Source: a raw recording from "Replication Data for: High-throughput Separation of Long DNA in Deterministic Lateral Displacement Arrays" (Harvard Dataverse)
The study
The authors pump stained, purified DNA of several lengths and concentrations through PDMS micropillar arrays (pitch about 18 µm, gaps 2.8 µm, row shift 1/50) at different pressures, and measure where across the channel it leaves. There are no cells or enzymes; transport is passive.

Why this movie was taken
It is one recording from a series on 5 kbp fragments at two concentrations and several pressures, made to compare lateral outlet position with flow speed and DNA length. Here: 32.7 µg/mL (below the overlap concentration), 1000 mbar, mean speed in the gaps about 7300 µm/s, buffer 5x TE with 3% beta-mercaptoethanol plus Pluronic, 22 °C. View: array outlet region; the sample is fed in along one side, next to DNA-free buffer. Flow is bottom to top (inferred). Grey: widefield fluorescence of YOYO-stained DNA; pillars are unstained. 10x, 1.6 µm/pixel, about 819 µm field. 220 consecutive raw frames, 32.5 ms apart (exposure 31 ms), 26.41 to 33.52 s of a 60 s recording; flow start unknown. DNA crosses many pillar pitches per frame, so molecules blur and apparent pattern motion can be aliased. Fixed contrast, gamma 0.7, light smoothing; brightness is not comparable between movies.

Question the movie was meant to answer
Where across the array does 5 kbp DNA leave at this pressure and concentration, and does the stream's position, width or brightness change over time?

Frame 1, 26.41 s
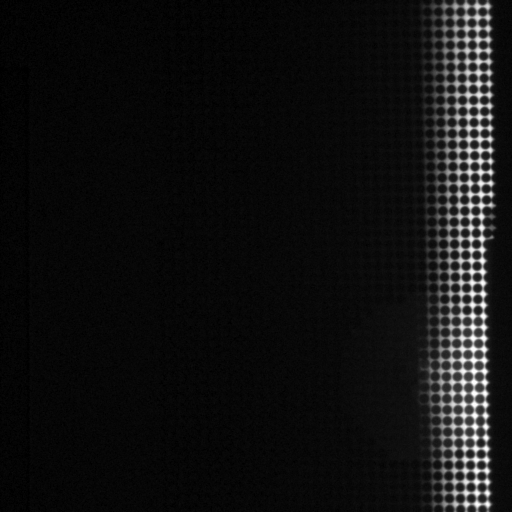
Pressure is driving dilute 5 kbp DNA coils past PDMS pillars at about 7 mm/s. Each successive pillar row is shifted by 1/50 of a pitch, a slant that runs away from the sample-side wall downstream. In such arrays, particles above a critical size (about 0.6 µm here, from the usual rigid-sphere formula) are bumped along the slant, while smaller ones zigzag and follow the mean flow. A relaxed 5 kbp coil is probably somewhat smaller than that, but gap shear at this speed should stretch it, so its effective size is not fixed. The experiment asks where these molecules exit and whether that outlet position holds.

At present the DNA occupies a continuous band five to six pillar columns wide, about 100 µm, along the sample-side wall. YOYO signal is strongest at the wall and fades over several columns into nearly DNA-free buffer. The inner edge stays nearly parallel to the wall instead of tracking the slant, which favours zigzag transport; diffusion and column-to-column mixing probably soften it. Even signal along the flow suggests a steady stream, though one frame cannot prove it. Faint halos around some inner-edge pillars could be adsorbed or slowly moving DNA. The slightly lit pillars and haze nearby may be out-of-focus light.

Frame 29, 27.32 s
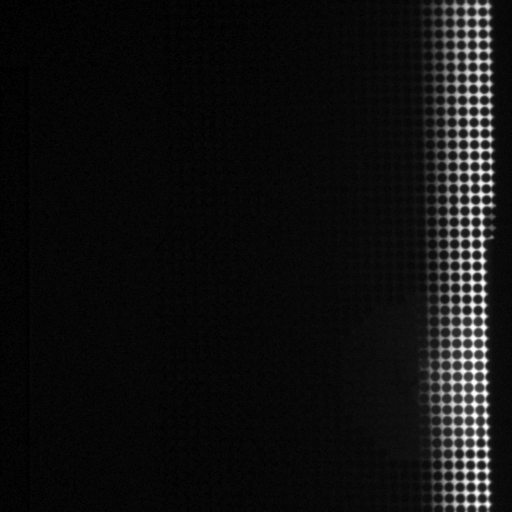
The DNA stream is in steady state: its position, width and fade into buffer show no change beyond frame-to-frame flicker over 0.9 s. Allowing for slower flow between the gaps, molecules probably cross the field in a few tenths of a second, so successive DNA populations are taking the same lateral route. That makes the near-wall band a maintained transport pattern and strengthens the case for zigzag motion, while blur still hides individual coils and any brief stretching.

The faint rims stay on the same inner-edge pillars, which fits retained DNA or a fixed local flow path. My out-of-focus reading of the lit pillars now looks less likely, because lit and dark pillars meet abruptly from one neighbour to the next. A thin DNA-bearing film above pillars that have locally lifted off their seal could explain this, and also the hazy patch and the slightly wider band there, but this is a guess.

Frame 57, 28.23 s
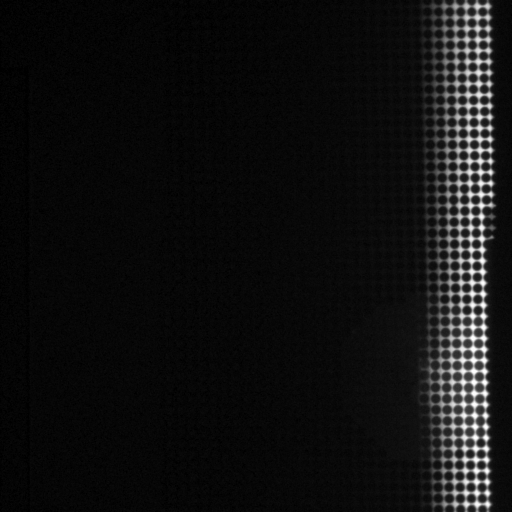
The DNA stream stays in steady state: over another 0.9 s its outlet position, width and fade into buffer do not shift beyond flicker, although several transit times' worth of molecules have probably passed. At 27.94 to 28.03 s two faint spots pass slowly, one at the stream's inner edge and one nearly 300 µm from the wall. They creep at roughly 0.3 to 0.5 mm/s, far below the mean flow, and edge slightly toward the wall. They are probably large DNA or debris held up close to pillars, then lost to view once they speed up or leave focus.

The fixed pattern adds one clue to the zigzag reading. Where the sample-side wall steps outward and a new pillar column begins, the first wall-side gaps are only about a quarter as bright as their neighbours, yet within about five rows downstream the new lane exceeds 90%. Fully bumped coils would stay in their slanted lanes and leave this one depleted, so DNA is probably crossing into it with the fluid, possibly helped by diffusion. Shallow gaps alone do not explain the dim start: in slower recordings of the same array, with more concentrated DNA, these gaps are much better filled.

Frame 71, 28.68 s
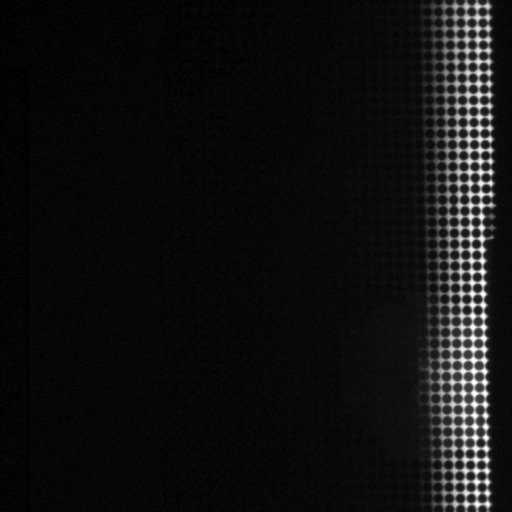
The DNA stream stays in steady state over another 0.45 s: its outlet position, width and fade into buffer hold within frame-to-frame flicker. The rims, lit pillars and depleted gaps at the wall step also stay fixed.

The steadiness also bears on polymer elasticity. In other pillar-array work, concentrated long DNA can store enough elastic stress to make the flow fluctuate or form waves. Here no bands, waves or sideways wandering appear. From published relaxation times for longer DNA, a 5 kbp coil should relax in roughly a few milliseconds, comparable to its travel time between pillar rows. Gap shear can therefore probably stretch each coil briefly, with partial recovery before the next gap. Below overlap, neighbouring coils interact too little for this to disturb the whole stream noticeably. The 31 ms exposure would average out faster fluctuations, so only slow or large-scale instability is argued against.

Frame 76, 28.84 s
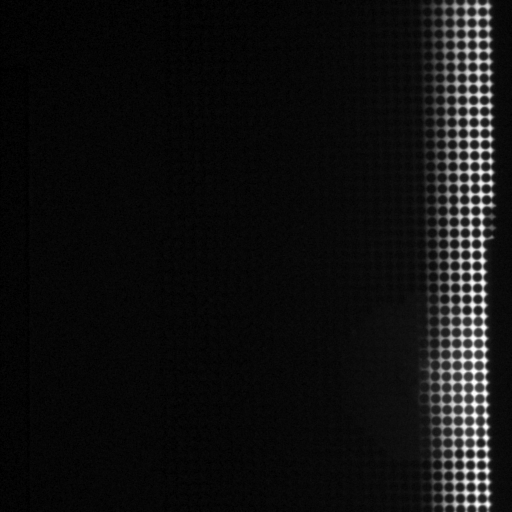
The DNA stream remains in steady state. Over these 0.16 s, less than about one crossing of the field, its outlet position, width and fade into buffer vary only within flicker, and the rims, lit pillars and depleted gaps at the wall step stay fixed. So short an interval adds little evidence for stability.

The steady pattern does let me revise the role I gave diffusion. Scaling from published values, a 5 kbp coil probably diffuses at about 2 µm²/s, or roughly 1 µm sideways during a field crossing, against an 18 µm pillar pitch. Diffusion therefore cannot refill the new wall-side lane within a few rows, and probably contributes little to the multi-column fade unless transit through the upstream array is long. Fluid exchange between lanes, or unequal bumping among coils of varying stretch, is likelier, though the frames cannot separate these.

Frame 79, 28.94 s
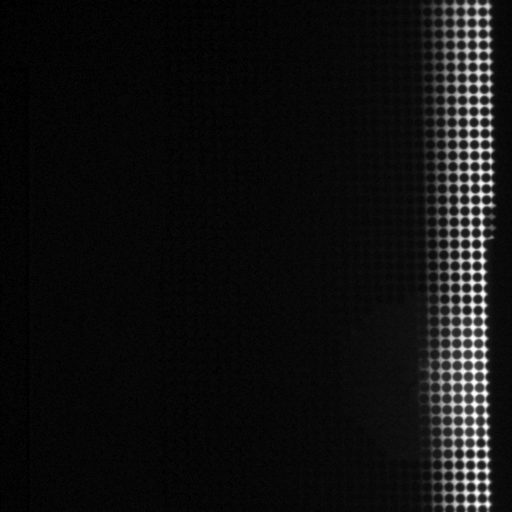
The DNA stream remains in steady state: over this 0.1 s its outlet position, width and fade into buffer stay within flicker. The depleted gaps at the wall step and the lit pillars also hold. The interval covers only part of a field crossing, so it adds almost nothing about long-term drift, but it shows no sudden surge or loss of DNA supply.

The faint rims on the inner-edge pillars brighten and dim slightly between frames, with no trend. That could be a few DNA molecules passing along a sparsely populated lane, but camera noise on such a weak signal could look the same. It therefore neither confirms nor excludes adsorbed DNA; it only shows no detectable accumulation or release.

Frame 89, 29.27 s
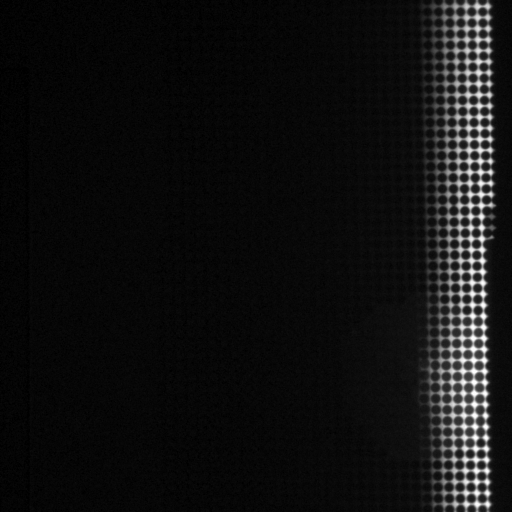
The DNA stream remains in steady state over another 0.33 s, roughly one field crossing. Much of the DNA in view has probably been replaced, yet outlet position, width and fade into buffer stay within flicker. The rims, lit pillars and depleted gaps at the wall step also persist, so supply and lateral routing show no detectable change.

The inner edge is a firmer clue to zigzag transport than it looks. About 46 pillar rows are in view, and between the upstream and downstream ends of the stream the pillar columns drift nearly 15 µm away from the wall. Fully bumped coils would carry the edge with them, but the stream's inner edge stays parallel to the wall within about 2 µm at those two ends. DNA still hugging the sample-side wall at the outlet, after any bumping in the upstream array would have accumulated, and the refilled wall lane agree. Most coils therefore probably behave as smaller than the critical size, though a partly bumped fraction could contribute to the inner fade.

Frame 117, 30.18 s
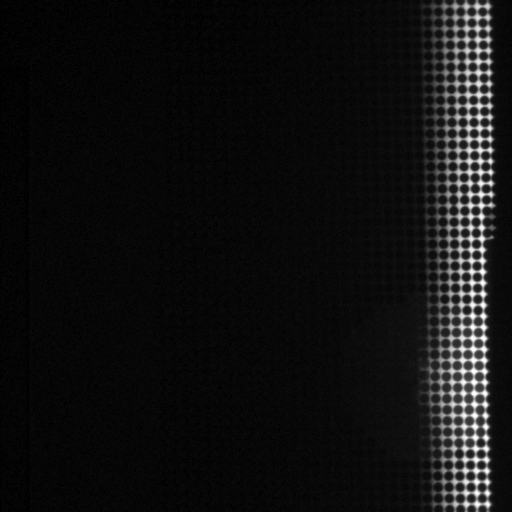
The main DNA stream remains in steady state over another 0.9 s, probably several field crossings, with outlet position, width and fade into buffer within flicker and no sign of drifting supply or clogging. A rare object does cross the buffer. At 29.40 s something faintly fluorescent, about 330 µm from the wall, is almost halted between pillars and smeared sideways. It edges some 6 µm toward the wall, then is swept downstream as a lengthening streak, at about 3 mm/s by 29.49 s. It could be a long molecule, aggregate or debris particle snagged briefly on a pillar.

The fixed pattern complements the wall-lane argument. Followed downstream along the slanted columns, the innermost DNA-bearing lane loses nearly half its brightness between the lit pillars and the outlet end, while the new wall-side lane fills. Fully bumped coils would keep that lane bright, so the paired loss and gain fits DNA crossing between lanes toward the wall with the mean flow.

The rims' persistence slightly favours replenished DNA over a permanently stuck layer, which could bleach under continuous illumination. This is weak evidence, because mercaptoethanol slows YOYO bleaching and the illumination dose is unknown.

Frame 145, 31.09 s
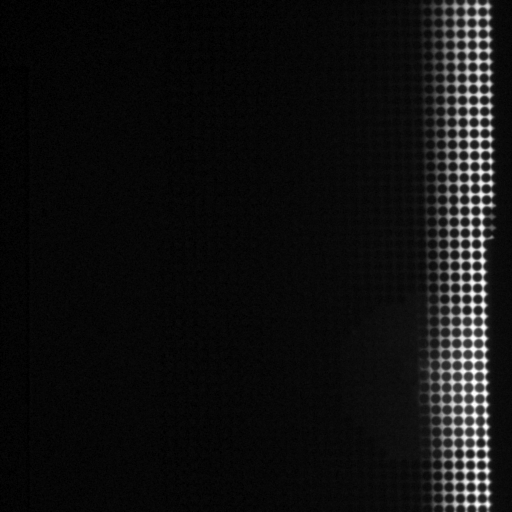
The main DNA stream remains in steady state over another 0.9 s, with outlet position, width and fade into buffer unchanged, but a rare, larger object takes a different route. From 30.60 to about 30.85 s one faintly fluorescent object crosses the DNA-poor buffer, about 340 µm from the sample-side wall, visible in every frame on the way. It travels the way inferred for the flow, and it shifts about 14 µm sideways in about 40 rows, staying in a single slanted lane. That is what bumping along the pillars looks like.

It averages about 3 mm/s, plausible against 7.3 mm/s in the gaps because flow slows between them, and confirms a field crossing of a few tenths of a second. On the way it slows from about 4 to 2 mm/s, its blur shortens from about 130 to 60 µm, and it becomes dimmer and wider, so it is probably drifting out of focus toward slower fluid near floor or ceiling. It could be a DNA aggregate, an unusually long molecule or fluorescent debris. The contrast with the wall-hugging stream fits most 5 kbp coils staying below the critical size.

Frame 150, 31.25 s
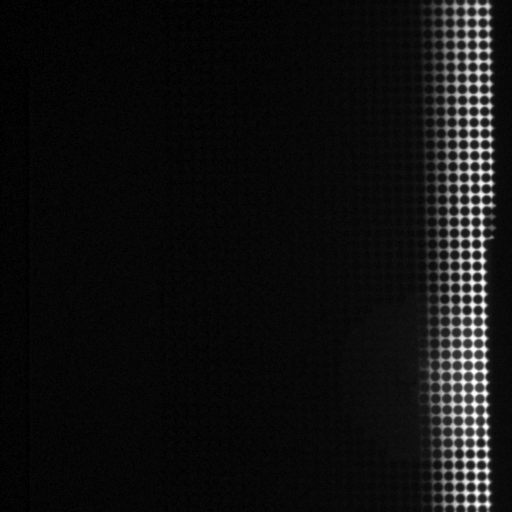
The DNA stream remains in steady state: over 0.16 s, probably a bit over half a field crossing, its outlet position, width and fade into buffer vary only within flicker. No new streak is visible in the DNA-poor buffer, so the object seen around 30.7 s left no detectable change in supply or routing.

The buffer beside the stream is not completely dark. Faint fluorescence outlines dark pillars many columns beyond the main edge, which could mean a trace of DNA, perhaps partly bumped coils, travels there. A similar glow lies just outside the sample-side wall, where no DNA can flow, so scattered light from the stream probably supplies part of it; unbound dye could add more. Inside the hazy patch the pillars become nearly as bright as the fluid around them, and they turn dark again abruptly at its border. That fits my guess of a thin fluorescent film above locally lifted pillars, since fluid over the pillar tops would fill in their dark silhouettes. If so, some DNA there could bypass the gaps and escape sorting by size.

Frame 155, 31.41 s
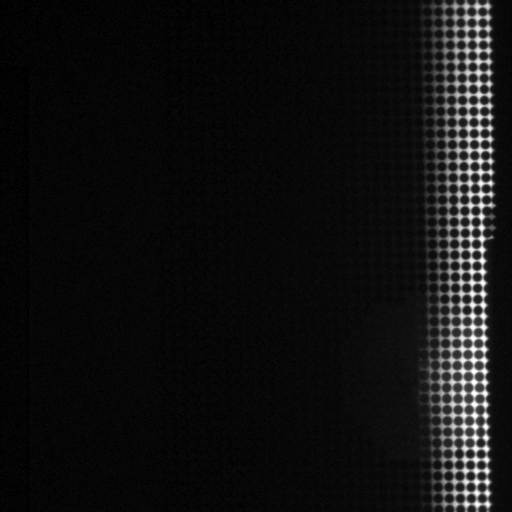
The DNA stream remains in steady state over another 0.16 s, roughly half a field crossing. Its outlet position, width and fade into buffer vary only within flicker. The hazy patch, lit pillars, faint rims and depleted gaps at the wall step also hold, and no new streak crosses the DNA-poor buffer. Objects like the one near 30.7 s therefore seem to be rare rather than a continuous second stream.

Only the brightest spots in the wall-side lanes, a few per cent of their area, reach display white, so DNA content there can still be followed, and it varies by well under 1%. The dimmer inner columns are the more sensitive gauge of partial bumping, because coils shifted along the slant should brighten them first. They are equally steady here, so the balance between zigzagging coils and any partly bumped fraction is probably constant on this timescale.

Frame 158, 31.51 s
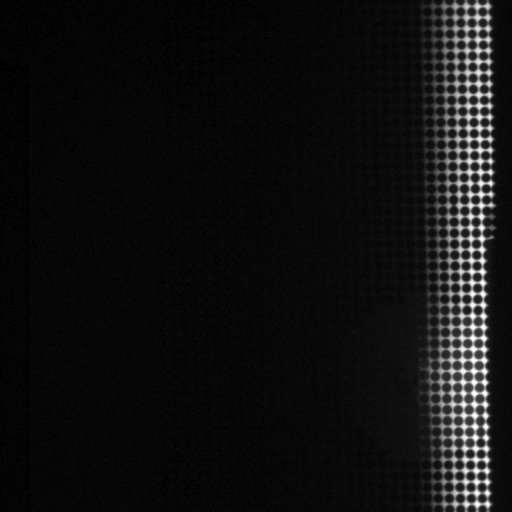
The DNA stream remains in steady state over another 0.1 s, only part of a field crossing. Its outlet position, width and fade into buffer vary only within flicker, and no new streak enters the DNA-poor buffer, so supply and lateral routing show no change but the evidence for stability barely grows.

The lit pillars add a small clue about the suspected leak. Within that region, pillars in the DNA-rich wall-side columns are brighter than those in the inner columns, so the signal over the pillars follows the stream's own lateral profile. A thin film over lifted pillars, fed by the DNA lanes around it, would probably look like this. Scattered light could give the same gradient, but not easily the abrupt return to dark pillars at the upstream border. If a film exists, it has not spread much DNA sideways: the stream's inner edge lies only about 5 to 10 µm farther from the wall there, roughly a third to half of a pillar pitch.

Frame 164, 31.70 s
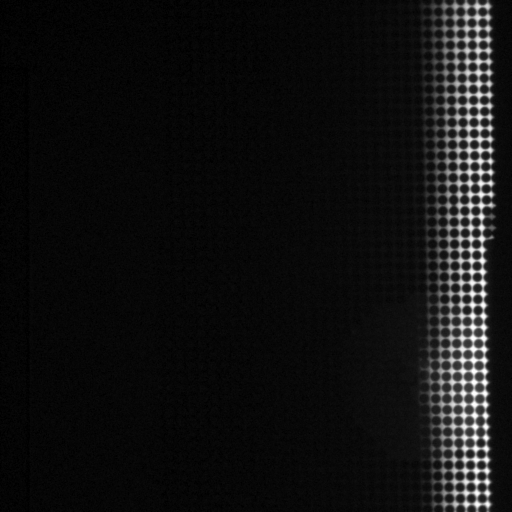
The DNA stream remains in steady state over another 0.19 s, probably somewhat more than half a field crossing. Its outlet position, width and fade into buffer vary only within flicker, the dimmer inner columns show no trend, and no new streak crosses the DNA-poor buffer. The faint rims and depleted gaps at the wall step also hold, so supply and routing show no detectable change.

The suspected leak is stable too. The hazy patch has a rounded outer edge, and the change from lit to dark pillars at its upstream end stays on the same pillars. A rounded area spanning both stream and buffer would suit a blister where driving pressure has lifted PDMS from its seal, though this remains a guess. If so, the lifted area is not visibly spreading, and any DNA bypassing the gaps there is probably a constant fraction.

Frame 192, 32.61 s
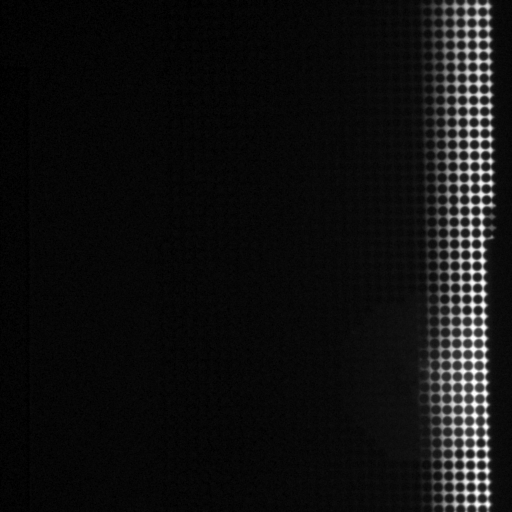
The DNA stream remains in steady state over another 0.9 s, probably several field crossings. Its outlet position, width and fade into buffer vary only within flicker, and the rims, depleted wall-step gaps and suspected leak hold. No new streak is evident in the DNA-poor buffer.

My earlier statements that DNA supply is steady need narrowing: YOYO signal reports how much DNA occupies each lane, not how fast it passes. At these gap sizes and speeds the Reynolds number is only about 0.02, so fluid paths should barely depend on flow speed. Coils that zigzag with the fluid would therefore keep nearly the same outlet position and brightness even if pressure drifted modestly. The steady band shows that the proportion of DNA-bearing to DNA-free fluid and the lateral routing are stable. It also suggests that any speed variation was too small to stretch or deform coils enough to change their bumping noticeably.

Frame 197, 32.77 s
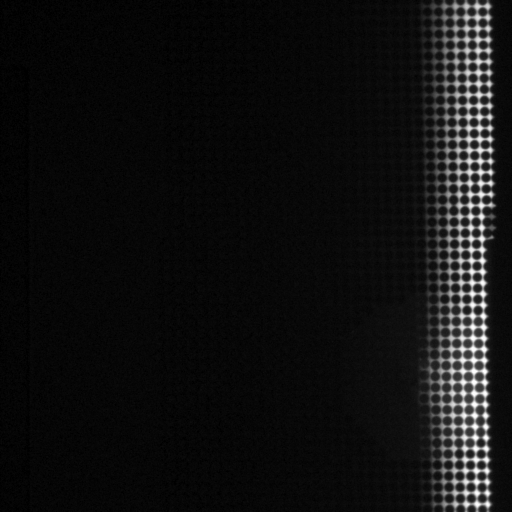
The DNA stream remains in steady state over another 0.16 s, roughly half a field crossing. Its outlet position, width and fade into buffer vary only within flicker, no new streak crosses the DNA-poor buffer, and the suspected leak and depleted wall-step gaps hold.

The extra faint inner lane beside the suspected leak also persists, and it still fades out within several rows downstream. Fully bumped coils would carry this signal onward along the slanted lane. Zigzagging coils could lose it this way: about 1/50 of a lane's flow crosses toward the wall at each row, so a lane holding DNA only in its wall-side streamlines would empty quickly. DNA retained on those pillars, or a film above them, would also end locally, so the fade fits zigzag transport without proving it.

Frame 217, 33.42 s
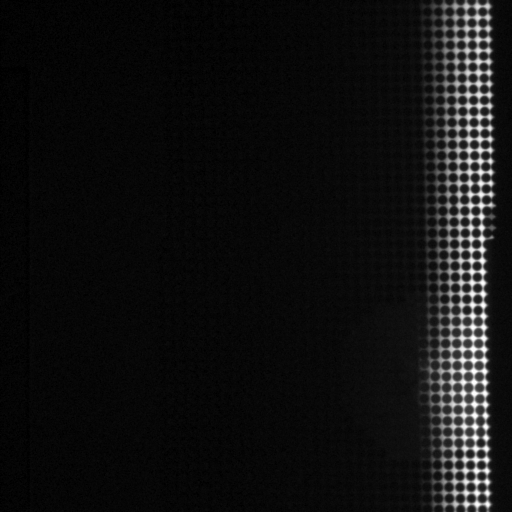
The DNA stream remains in steady state over another 0.65 s, probably a couple of field crossings. Its outlet position, width and fade into buffer vary only within flicker, no new streak crosses the DNA-poor buffer, and the suspected leak holds. Over the 7 s followed so far, coils have kept leaving within about 100 µm of the sample-side wall, with no detectable drift or elastic instability, as expected if most 5 kbp coils zigzag.

The depleted gaps at the wall step, still dim, may reflect coil size rather than only gap geometry. The first fluid entering a new lane probably comes from thin streamlines hugging pillars or wall, where a coil's finite size would keep its centre out. Farther downstream, crossing streamlines could carry coils in. This is a guess. It would also make the gaps a local sign that coils, though below the critical size, are not negligible beside these streamlines.

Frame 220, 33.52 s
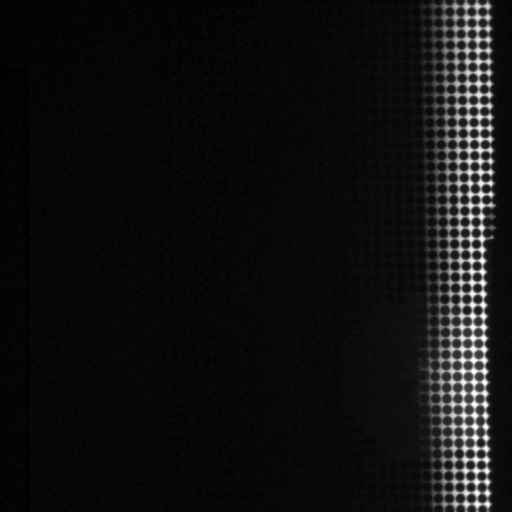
The DNA stream remains in steady state over this last 0.1 s, only part of a field crossing. Its outlet position, width and fade into buffer vary only within flicker. The rims, suspected leak and depleted wall-step gaps hold, and no new streak crosses the DNA-poor buffer.

Over the 7.1 s followed, 5 kbp coils have kept leaving within about 100 µm of the sample-side wall. The simplest reading is still that most zigzag with the fluid because even at this shear their effective size stays below critical. The inner fade could be a partly bumped fraction, or DNA spread during loading and upstream transport. A single outlet view cannot separate these. Comparing the fade with the stream's profile at the array inlet, or at lower pressure, could show whether stretching changes how strongly coils are bumped.

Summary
Pressure drives dilute 5 kbp DNA coils between PDMS pillars whose rows shift gradually away from the sample-side wall. Particles above a critical size are bumped along this slant; smaller ones zigzag with the mean flow. From 26.41 to 33.52 s, probably about two dozen field crossings, YOYO-stained DNA stayed in a stream five to six columns wide along that wall, fading inward into buffer. It showed no detectable drift, waves or clogging. The stream's inner edge runs parallel to the wall while the pillar columns slant away from it, and a new wall-side lane refills with DNA; both favour zigzag transport, so most coils probably behave as smaller than the critical size even if gap shear briefly stretches them. The inner fade could come from a partly bumped fraction or from spreading upstream. The clearest event was one fluorescent object bumped along a lane through the DNA-poor buffer at 30.60 to 30.85 s; fainter objects appeared at 27.94 to 28.03 s and 29.40 to about 29.5 s. None disturbed the stream. Faint rims, lit pillars and a hazy patch persisted throughout.

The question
The movie answers clearly for outlet position and partly for mechanism. At 1000 mbar and 32.7 µg/mL, about 95% of the DNA signal leaves within about 100 µm of the sample-side wall, brightest in the wall-side columns. Over all 220 frames the inner edge moved by no more than about 0.5 µm. Total signal stayed within about 1%, its slight rise being shared by regions without DNA; the dim inner columns rose about 1%. The movie covers only 7 s and one outlet view, so it cannot show slower drift, start-up behaviour or the bumped fraction, nor by itself any effect of pressure or DNA length. In single companion recordings at this concentration the inner edge lies within about 5 µm of this position at 500 mbar, and along most of the field some 10 to 20 µm farther from the wall at 2000 mbar, which may mean more bumping but needs replicates.

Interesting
1. The new lane at the wall step starts about a quarter as bright as its neighbour and fills within about five rows. Coils probably enter with crossing fluid, while their finite size excludes them from the first thin streamlines. The gaps are much better filled in slower recordings at tenfold DNA, which argues against shallow gaps alone. I am moderately confident about crossing, less about exclusion. Compare a small dye with several DNA lengths at the same step and concentration.

2. The object at 30.60 to 30.85 s stayed in one slanted lane about 340 µm from the wall, as a bumped aggregate, long molecule or debris particle would, and slowed from about 4 to 2 mm/s. The object at 29.40 s instead paused and edged toward the wall before being swept on. Rare events are fairly certain; their identity is not. Record faster, count events before and after filtration, and test DNase sensitivity.

3. Abruptly bordered lit pillars and the hazy patch suggest that DNA passes over locally lifted pillars, escaping size sorting. In companion recordings of the same spot, the light over these pillars relative to the gaps is weakest at 20 mbar and strongest at 2000 mbar, as lifting by pressure would predict, although DNA concentration also differed. A small irregular bright clump sits near the patch centre in the recordings, so trapped debris may have spoiled the seal, and the rims beside it may be retained material. Confidence is moderate. Confocal sections at several pressures would test lifting; a DNA-free buffer flush would separate flowing from adsorbed DNA.

